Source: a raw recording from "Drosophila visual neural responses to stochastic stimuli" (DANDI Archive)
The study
The authors image neurons of the motion-detection circuit in the optic lobe of living fruit flies by two-photon microscopy while the flies view visual stimuli. They alter ion channel expression in single cell types to ask how the timing of excitatory and inhibitory inputs sets the speed tuning of the direction-selective T4 and T5 cells. Mi1 is one of the excitatory inputs to T4.

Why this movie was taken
It is one of many recordings in the collection, from a female control fly with no manipulation listed (Mi1_GC6f); other recordings come from flies with altered channels or receptors in Mi1. Mi1 neurons carry GCaMP6f, which brightens as calcium rises. One grayscale fluorescence panel. The clip is an excerpt (raw frames 3983-4762 of 11576), 0 to 59.69 s, 195 frames, each averaging 4 raw frames (about 0.31 s, assuming 13 Hz; the file's series header says 3 Hz, taken to be an error). Faster changes are blurred. Contrast is fixed, with light smoothing and 2x enlargement. Stored frames appear already motion-corrected, so black margins or jumps may occur; stripes or uniform flicker are probably stray stimulus light. Scale, orientation and the stimulus during the clip are not recorded. The clip was not chosen for its content and may be uneventful.

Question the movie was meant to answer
How does calcium in Mi1 neurons of a control fly behave over time during a visual stimulus session, and where in the field, if anywhere, does it change?

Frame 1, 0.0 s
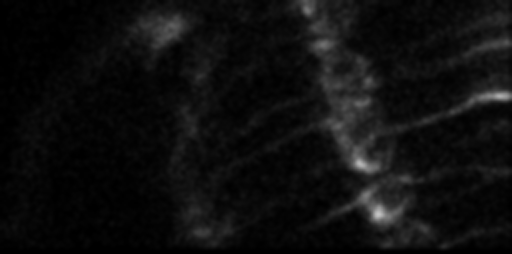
Mi1 neurons carry light-increment signals through the medulla, with roughly one cell per column and each column serving one point in visual space. In earlier work, photoreceptors were shown to inhibit L1 when light rises; L1 then releases less inhibitory glutamate, Mi1 depolarises, calcium enters, and Mi1 excites T4 with acetylcholine in layer M10. Each Mi1 has arbors in layers M1, M5 and M9/10, strung along one neurite.

That plan is visible here: thin, roughly parallel neurites cross a strongly fluorescent arbor layer, where branches curl into cup-like arbors, probably individual columns, and some continue toward a fainter second layer. Because neurites leave the stronger layer on both sides, it is unlikely to be the terminal M9/10 layer; M1 or M5 fits better, but without orientation I cannot say which.

The experiment asks when and where the Mi1 calcium rises as light changes, the control for flies with altered channels or receptors.

At this moment GCaMP6f fluorescence is uneven, strongest in the bases of two cups and one neurite. This could mean higher calcium there, but sensor amount, membrane density and focal depth could produce the same pattern. Only change over time can separate activity from anatomy.

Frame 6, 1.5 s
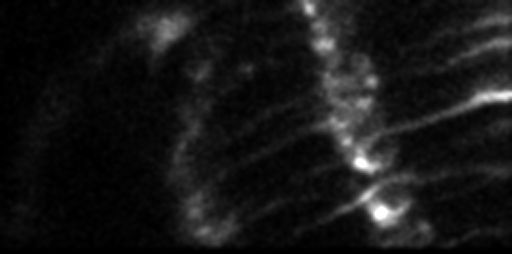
Mi1 calcium fell and then rose together across the neighbouring columns in view. Fluorescence sank over the first 0.6 s, jumped by 0.9 s, and was well above its starting level by 1.2 to 1.5 s. Both arbor layers and the connecting neurites took part. The outlying patch beyond the fainter layer changed less, so it may hold less responsive Mi1 membrane.

A light decrement followed by an increment over many columns would explain this: L1 glutamate release first rises, inhibiting Mi1, then falls, so Mi1 depolarises and calcium channels open. That is a guess, since the stimulus is unknown. The fall from a visible baseline suggests that calcium can be adjusted in both directions, though part of it may be decay from an earlier response. Arbor shapes stay in place and the dark background does not brighten, arguing against focus drift or stray light.

The cup bases gain most in absolute brightness, but abundant sensor there could exaggerate this.

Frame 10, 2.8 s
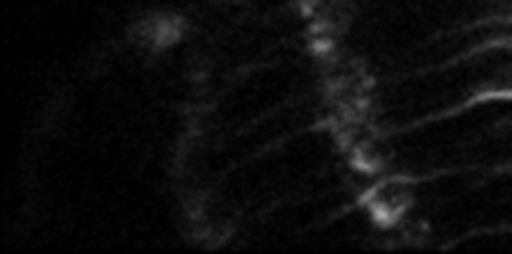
Mi1 calcium is now falling across all the columns in view, in a steady decline over about 1.3 s, whereas most of the preceding rise came in a single step. Both arbor layers dim together, each losing about half its signal, and the fainter one almost fades into the background. The cup bases, which were at the display's ceiling at 1.5 s, lose their bright cores by 2.8 s.

Calcium entry has probably dropped as L1 inhibition returned or the light response adapted, leaving pumps and exchangers to clear calcium. GCaMP6f usually decays within several hundred milliseconds, so this slower fall suggests that drive or clearance, not the sensor alone, sets its pace.

The neurites lose nearly as large a share as the arbors, those between the layers about 40% and the far-side ones more than half, so calcium falls along the whole cell rather than in the arbors alone. The neurites between the layers stay sharp, which argues against focus loss.

The outlying patch dims clearly too, weakening my suggestion that it holds less responsive membrane.

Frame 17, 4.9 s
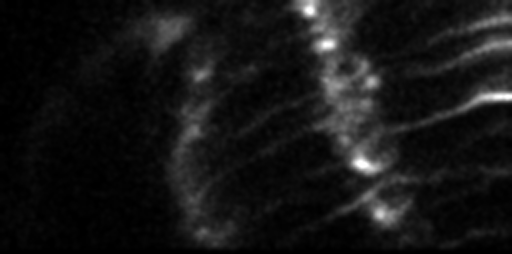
Mi1 calcium recovers across the columns in view, but more gradually than in the first rise. Both arbor layers are still dim at 3.1 s, climb together to about 3.7 to 4.3 s, dip slightly at 4.6 s and rise again by 4.9 s. Renewed light-driven relief from L1 inhibition could restart calcium entry. The slower climb might reflect a weaker or more gradual input, or simply recovery from suppression.

The neurites on the far side of the stronger layer brighten alongside the arbors by 3.4 to 3.7 s, so calcium rises along the whole cell at once, either entering the neurites directly or spreading into them from the arbors.

The last part of this rise is less certain. A ring-like arbor becomes clear, a neurite crossing the lowest cup fades, and the outlying patch changes shape, so the brain has probably shifted slightly in depth. That cup dims after 4.3 s while its neighbours brighten, so I would not read its fall as a column-specific response.

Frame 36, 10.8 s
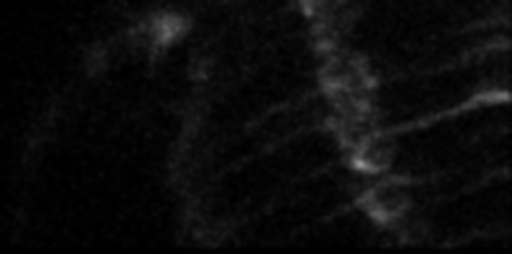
Mi1 calcium stays raised across the columns for about five seconds, climbs to its highest level so far at 9.5 s, then falls in all of them to about a third of that by 10.8 s. The raised period is uneven: every column dips for one step near 6.2 s, both arbor layers are high again at 6.8 s, and the upper columns weaken from then until the final climb. The 9.5 s peak lifts both layers, the ring-like arbor, the two lowest cups and the neurites together. At 10.8 s all are far dimmer but still in place, which argues against focus loss.

The plateau suggests continuing calcium entry rather than slow clearance. Sustained light could supply it, but so could fast flicker, blurred here by averaging. The final fall is continuous, halving in about 0.8 s, somewhat faster than the decline before 2.8 s, and would fit a light decrement: L1 inhibition returns, Mi1 hyperpolarises and calcium channels close.

The outlying patch peaks slightly later, dims less than the arbors and ends somewhat dimmer than at 4.9 s. It may be a less responsive or slower structure, and drift in depth may contribute. Drift could also explain the earlier dimming of the upper columns.

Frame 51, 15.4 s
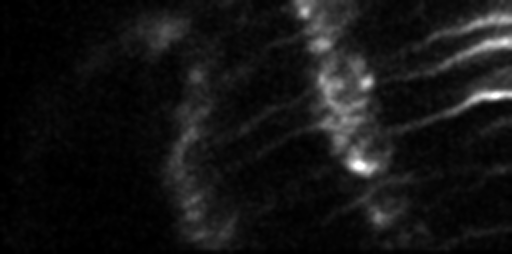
Mi1 calcium rises in two bouts, a modest one by 11.7 s and a larger one between 13.8 and 15.4 s, with a partial fall between them. Both arbor layers follow this sequence. At 15.4 s the ring-like arbor and the base of the cup below it are bright again, so the drop at 10.8 s was a reversible change in activity, not bleaching or lost sensor. Repeated relief from L1 inhibition, as light rises and falls over many columns, would probably produce this.

The two upper far-side neurites gain most, more than doubling in the second bout, as does the second layer; the neurites between the layers stay faint, gaining from about a fifth to three-quarters. Calcium may enter or spread more readily in the far segments, but those two neurites were barely in view at 10.8 s, so a depth shift may contribute.

The lowest cup peaks near 12.3 s and misses the second rise. Its crossing neurite also comes and goes, so I suspect movement before a column-specific response. The outlying patch hardly changes as the arbors brighten, which favours a separate structure, though depth could matter here too.

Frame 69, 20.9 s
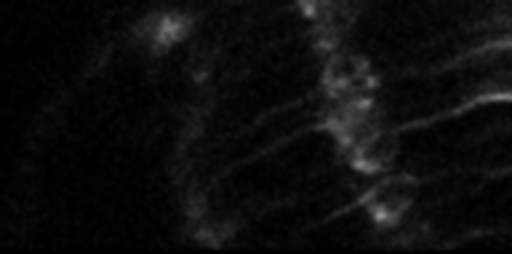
Mi1 calcium goes on rising to a peak at 16.6 s, sags across the columns until about 19 s, recovers by 20.0 s, then falls by more than 40% in a single step at 20.6 s and stays down at 20.9 s. Both arbor layers follow this course, and at 20.0 s the second layer is brighter than it was at 15.4 s. The base of the bright cup stays near the display's ceiling until the drop. Prolonged entry followed by fast closure of calcium channels would fit, as at 9.8 to 10.8 s; the sag between the two highs could be adaptation or a weaker drive. The two drops, about 10 s apart, might reflect a repeating stimulus, but two are too few to show it.

Two far-side neurites fade by 18.2 s while a third stays bright to 20.0 s, so columns may differ in drive, or the fading pair may have left focus.

The lowest cup flares at 20.0 s and ends slightly brighter than at 15.4 s. Its rim and crossing neurite also become clearer by 20.9 s, so depth shift remains likely. The outlying patch loses only about a third of its signal in the drop, again suggesting a separate or slower structure.

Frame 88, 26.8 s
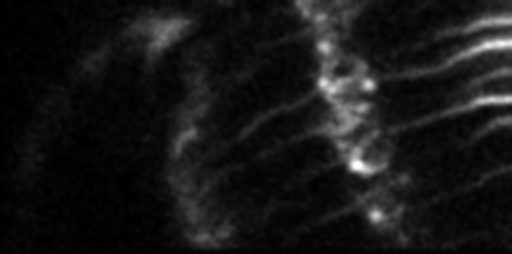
Mi1 calcium falls further to a low near 21.8 s, stays low to about 23 s, then rises in two bouts across the columns. Both arbor layers and the neurites are bright by 24.0 s, the arbors lose about a third of that by 25.8 s, and a stronger rise by 26.8 s returns the bright cup's base to the display's ceiling. Renewed relief from L1 inhibition would probably reopen calcium channels each time. This two-step recovery resembles the one after 10.8 s, and its larger rise again comes roughly 10 s after the previous one, which would suit a slow repeating cycle, although the smaller bout comes later after the drop than before.

Between bouts the far-side neurites dim about as much as the arbors, so calcium does not clearly change more slowly there. One below the brightest neurite, faint until now, appears with the 23.4 s rise and stays in view, so the plane probably shifted in depth as calcium rose.

The lowest cup's base brightens in both bouts, supporting movement as the reason it missed the earlier rise. The outlying patch doubles in the first bout, dims and recovers with the arbors, so my case for a separate structure weakens; it may be responsive Mi1 membrane after all.

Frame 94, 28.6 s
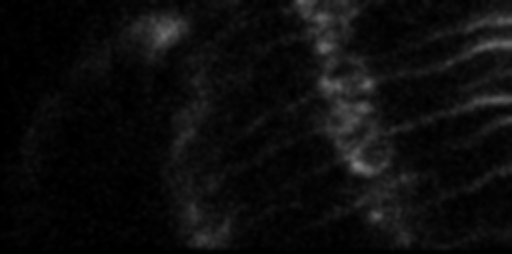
Mi1 calcium drops across all the columns almost as soon as it peaks. Both arbor layers lose about 30% of their signal within 0.3 s, the far-side neurites up to nearly half, and the bright cup's base falls from the display's ceiling. After a further dip at 27.4 s, a small, uneven rebound at 27.7 to 28.0 s does not last, and by 28.6 s the arbors are at half their peak. Returning L1 inhibition would probably close calcium channels quickly, while the faint rebound could be weak renewed drive or a depth shift.

The similar two-step recovery after 10.8 s led to a long plateau, but this one does not, so the drive or the response must differ between episodes. Beyond the first step, the decline is no faster than the one before 2.8 s: each roughly halves the signal in 1 to 2 s.

The far-side neurites dim in the same first step, so calcium there changes as promptly as in the arbors. The outlying patch does not dim in that step and keeps more of its signal throughout, so its identity stays open.

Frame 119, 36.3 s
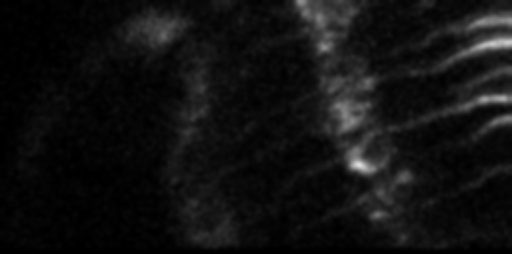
Mi1 calcium rebounds at 28.9 to 29.5 s, drops again at 29.8 s and then stays fairly low for about six seconds, interrupted by brief shared rises, before recovering unevenly by 36.3 s. Both arbor layers gain more than half in the rebound and lose it in the drop, which comes roughly 10 s after the falls near 10 and 20 s, strengthening the case for a repeating cycle of drive. A weaker rise near 30.5 s and a clear one peaking at 33.2 s interrupt the low period, which reaches its floor at 33.8 to 34.5 s. Repeated brief relief from L1 inhibition would probably do this. The lows are not silent, since the cups stay above background.

The bright cup's base and its far-side neurite take little part in the 33.2 s rise, while the lowest cup and the upper far-side neurites flare. Their columns may be driven less, but they may also have left focus.

From 34.8 s the uppermost far-side neurite brightens first; the bright cup's base and its neurite jump at 36.3 s, whereas the second layer is only modestly raised. The bright cup also regains its sharp rim and the ring-like arbor loses definition, so a depth shift probably contributes.

The outlying patch rises and falls with the arbors at 29 and 33 s, supporting responsive membrane.

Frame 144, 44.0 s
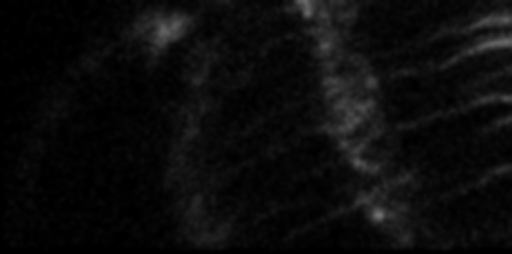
Mi1 calcium peaks at 36.9 and again at 37.5 s, then runs down in steps: it drops by 38.2 s, recovers partly at 39.4 to 39.7 s and falls everywhere to a low at 40.6 s. This is the fourth fall at a spacing of roughly 10 s, as a repeating return of L1 inhibition would produce. At the peak the second layer and the neurites between the layers gain a little, so the uneven recovery at 36.3 s was probably the start of a general rise.

Smaller shared rises follow at 40.9 and 41.8 s, and a larger one, strongest in the upper far-side neurites, at 43.4 to 43.7 s. That one lifts both arbor layers by over half and is lost in a single step at 44.0 s, so the low phase contains brief calcium entry.

The bright cup and the far-side neurite that runs into it look bright to 39.7 s, and their continuity suggests one Mi1 cell. As a share of its own peak, however, the cup holds up only about as well as the rest of the stronger layer, and it falls with the others from 40.0 s, so its column need not have had longer drive. The cup's rim and the neurite's junction with it blur by 41.5 s, so depth also shifts.

The outlying patch joins the rise at 43.7 s and the fall at 44.0 s, which favours responsive membrane.

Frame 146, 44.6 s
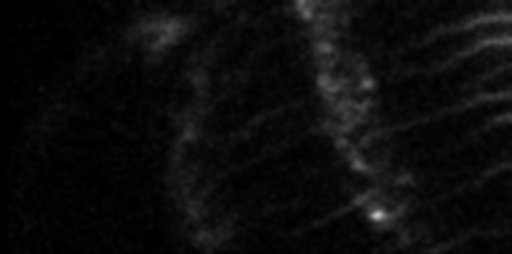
Mi1 calcium stays low across the columns. Both arbor layers and most neurites dim slightly by 44.3 s and partly recover by 44.6 s, a swing too small and brief to count as a clear response. A short dip in drive could cause it, but so could movement.

Movement probably explains much of what differs at 44.6 s. The stronger layer breaks up into distinct spots, the middle far-side neurite can be followed into the arbors, and another neurite becomes clearer between the layers, yet overall brightness hardly rises. Thin Mi1 branches have probably come into sharper focus.

The lowest cup's base is the exception, ending clearly brighter than at 44.0 s. This could be the start of renewed calcium entry there, but this cup has changed with depth before, so one bright spot is weak evidence for a column-specific response.

The outlying patch dims with the arbors at 44.3 s and recovers little.

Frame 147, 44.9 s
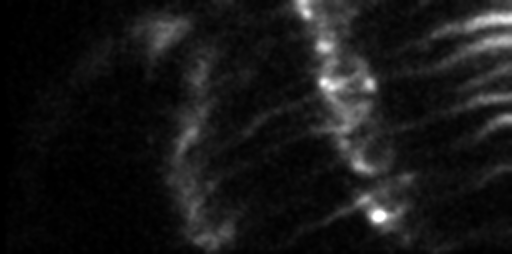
Mi1 calcium more than doubles across nearly all columns in a single 0.3 s step, ending the low state of the past second. Both arbor layers brighten together, as do the far-side neurites, so this is a shared rise like the one by 0.9 s. A light increment over many columns would probably do this, by cutting L1's glutamate release and letting Mi1 depolarise and open calcium channels. It comes when the next rise of a cycle of about 10 s would be due.

The gain is largest in discrete spots of the stronger layer, perhaps branch swellings where calcium enters, although abundant sensor would also exaggerate them. The lowest cup's base reaches the display's ceiling, so its brightening at 44.6 s may have been the first sign of this response.

Movement may still contribute: the outer part of the middle far-side neurite more than doubles, while its part near the arbors gains less and blurs. A depth shift alone would not readily brighten both layers together. The outlying patch gains about two-thirds, again consistent with weakly responsive Mi1 membrane.

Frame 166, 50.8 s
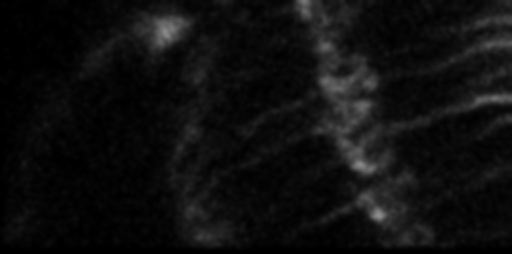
Mi1 calcium falls by about a third across the columns in one step at 46.5 s, returns in one step at 47.1 s, stays raised in the stronger layer to 49.8 s and drops everywhere from 50.2 s, to little more than half by 50.8 s. L1 inhibition that returns, lifts and returns again would probably produce this, closing and reopening calcium channels. The last drop is the fifth to arrive at a spacing of roughly 10 s, so a repeating drive is now likely, with briefer dips and rises inside each cycle.

The bright cup and its far-side neurite share the brief dip, but from 44.9 to 48.3 s they otherwise roughly double, while the two upper far-side neurites lose much of their brightness and do not hold the 47.1 s recovery. The neurite can now be followed into the cup, strengthening the view that they are one Mi1 cell. Its column may receive different drive, but the junction was indistinct at 44.9 s, so focus probably contributes. The final drop includes this cell.

The outlying patch goes on brightening after the arbors have levelled off, doubling by 47.4 s, and its curved extension becomes clearer; both then decline, and the patch ends near its starting level. It may be moving into focus or following the arbors with slower calcium, so its identity is not settled.

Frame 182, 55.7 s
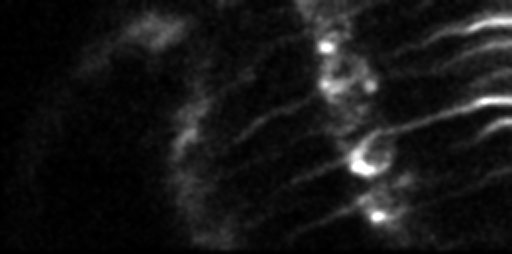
Mi1 calcium sinks to another low across the columns at 52.0 to 52.9 s, after a brief, partial recovery at 51.1 to 51.7 s, then returns in steps: a small rise at 53.5 s is lost at 53.8 s, a larger one follows at 54.2 s, and calcium surges by 55.7 s. Deepening and then lifting L1 inhibition would probably do this, reopening calcium channels in Mi1.

The surge is uneven. At 54.8 s the second layer and upper columns dip while the bright cup and lowest cup hold. By 55.7 s the bright cup, spots in the upper columns and several far-side neurites rise strongly, but the arbors just above the bright cup stay faint and the second layer gains mainly in its middle. Neighbouring columns may receive different drive, but the cup's rim and the ring-like arbor also sharpen, so a depth shift probably exaggerates the contrast.

A neurite now leaves the bright cup toward the second layer, in line with its far-side neurite, further supporting one Mi1 cell spanning both sides. The outlying patch sinks with the arbors to 52.9 s and recovers with them, more weakly and diffusely, by 55.7 s, which suits weakly responsive membrane.

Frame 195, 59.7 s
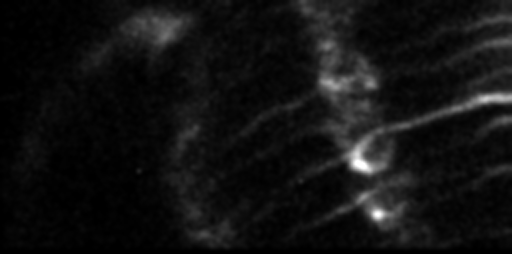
Mi1 calcium falls by about 40% across the columns within 0.6 s of the surge, recovers in both arbor layers from 56.6 s, climbs to a second and higher peak at 58.8 s, and drops by about a quarter in the last step at 59.7 s. Rapid return of L1 inhibition, its relief, and the start of another return would probably do this by closing and reopening calcium channels. The last drop falls where a cycle of about 10 s would place it, though the clip ends before showing how far it goes.

From 56.6 to 58.5 s the bright cup and its far-side neurite hold steady, whereas the upper columns and the uppermost far-side neurite weaken. All of them join the 58.8 s peak and the final drop, in which the bright cup loses about as large a share as the rest of the stronger layer. This probable Mi1 cell therefore differs from the upper columns, but need not outlast its other neighbours. The cup's rim and junction stay traceable from 57.8 s, but the junction's blur at 56.9 s shows that movement continues.

The outlying patch dims with the arbors at 56.3 s, brightens by 59.4 s and ends close to its 55.7 s level. Weakly responsive membrane could explain this, so its identity remains unsettled.

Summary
Mi1 neurons are columnar medulla cells that carry light-increment signals. In earlier work, brightening was shown to reduce L1's inhibitory glutamate release, which lets Mi1 depolarise, admit calcium and excite T4; GABAergic inhibition also helps shape these ON responses (PMC6845231).

Here, Mi1 calcium rose and fell across most visible columns, in both arbor layers and many neurites, on a slow cycle of about 10 s. It was generally higher near 5 to 10, 15 to 20, 45 to 50 and 55 to 60 s, less clearly so at 25 to 30 and 35 to 40 s, and fell near 10, 20, 30, 40 and 50 s. Briefer changes rode on this cycle: shared rises by 1.5, 33.2 and 43.7 s within low phases, and dips at 6.2, 46.5 and 56.3 s within high ones. The highest peak came at 9.5 s and the largest single step at 44.9 s, when calcium more than doubled within 0.3 s. The lows were not silent, and calcium sometimes sank below an already visible level, fitting graded control in both directions: in other work, activating L1 lowered Mi1 calcium (PMC6079023). Movement in depth complicated many local differences.

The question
The movie answers much of this. Mi1 calcium fluctuates about threefold and is largely shared among columns: 0.6 to 1.5 s, 9.5 to 11.1 s, 20.3 to 20.6 s, 44.6 to 44.9 s and 55.7 to 56.3 s show it best, because both arbor layers change together. The slow cycle explains roughly a third of the variation. Three other control recordings also cycle at about 10 s, as does one with a nicotinic receptor knocked down in Mi1, so a repeating stimulus is the likely cause, though its timing is not recorded.

Change is clearest in the stronger layer, especially the cup bases, and in the far-side neurites; the second layer is fainter but follows with a similar relative change. Local differences are less secure. Without stimulus timing I cannot assign response delays, say whether light level or flicker changed, or rule out spontaneous contributions, and 0.3 s averaging would hide fast flicker. This control fly alone says nothing about altered channels.

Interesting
1. Columns rise and fall together on a cycle of about 10 s, with variable briefer changes inside it. A wide-field stimulus of about 5 s on and 5 s off would be the simplest cause: in other work, Mi1 calcium jumps at the onset of a full-field flash, settles to a plateau and returns at light offset (PMC13211874). Behavioural state could add to it; octopamine is reported to modulate the T4 inputs Mi4 and Mi9 (PMC6845231). I have high confidence in the sharing and the cycle, moderate in a stimulus cause, low in a state effect. Aligning calcium to the stimulus, and recording in darkness while tracking walking, would separate them.

2. One probable Mi1 cell, the bright cup with its neurite, took little part in the rise at 33.2 s, roughly doubled from 44.9 to 48.3 s as the upper far-side neurites faded, and held steady from 56.6 to 58.5 s as the upper columns weakened. Yet it joined the shared falls near 40, 50 and 59.7 s, so I do not think it simply outlasts its neighbours. Its column may receive different drive, or it may drift in and out of focus. I have moderate confidence in the difference, low in its cause. Volume imaging with a calcium-insensitive marker and receptive-field mapping would test this.

3. The outlying patch and its faint curved extension follow the arbors, but more weakly and with a lag, as if smoothed over about half a second. This suggests responsive labelled membrane with slower calcium, perhaps another Mi1 layer, with depth shifts adding to it. I have moderate confidence that it responds, low in any identity. A structural stack with layer markers, or sparse labelling, would identify it.

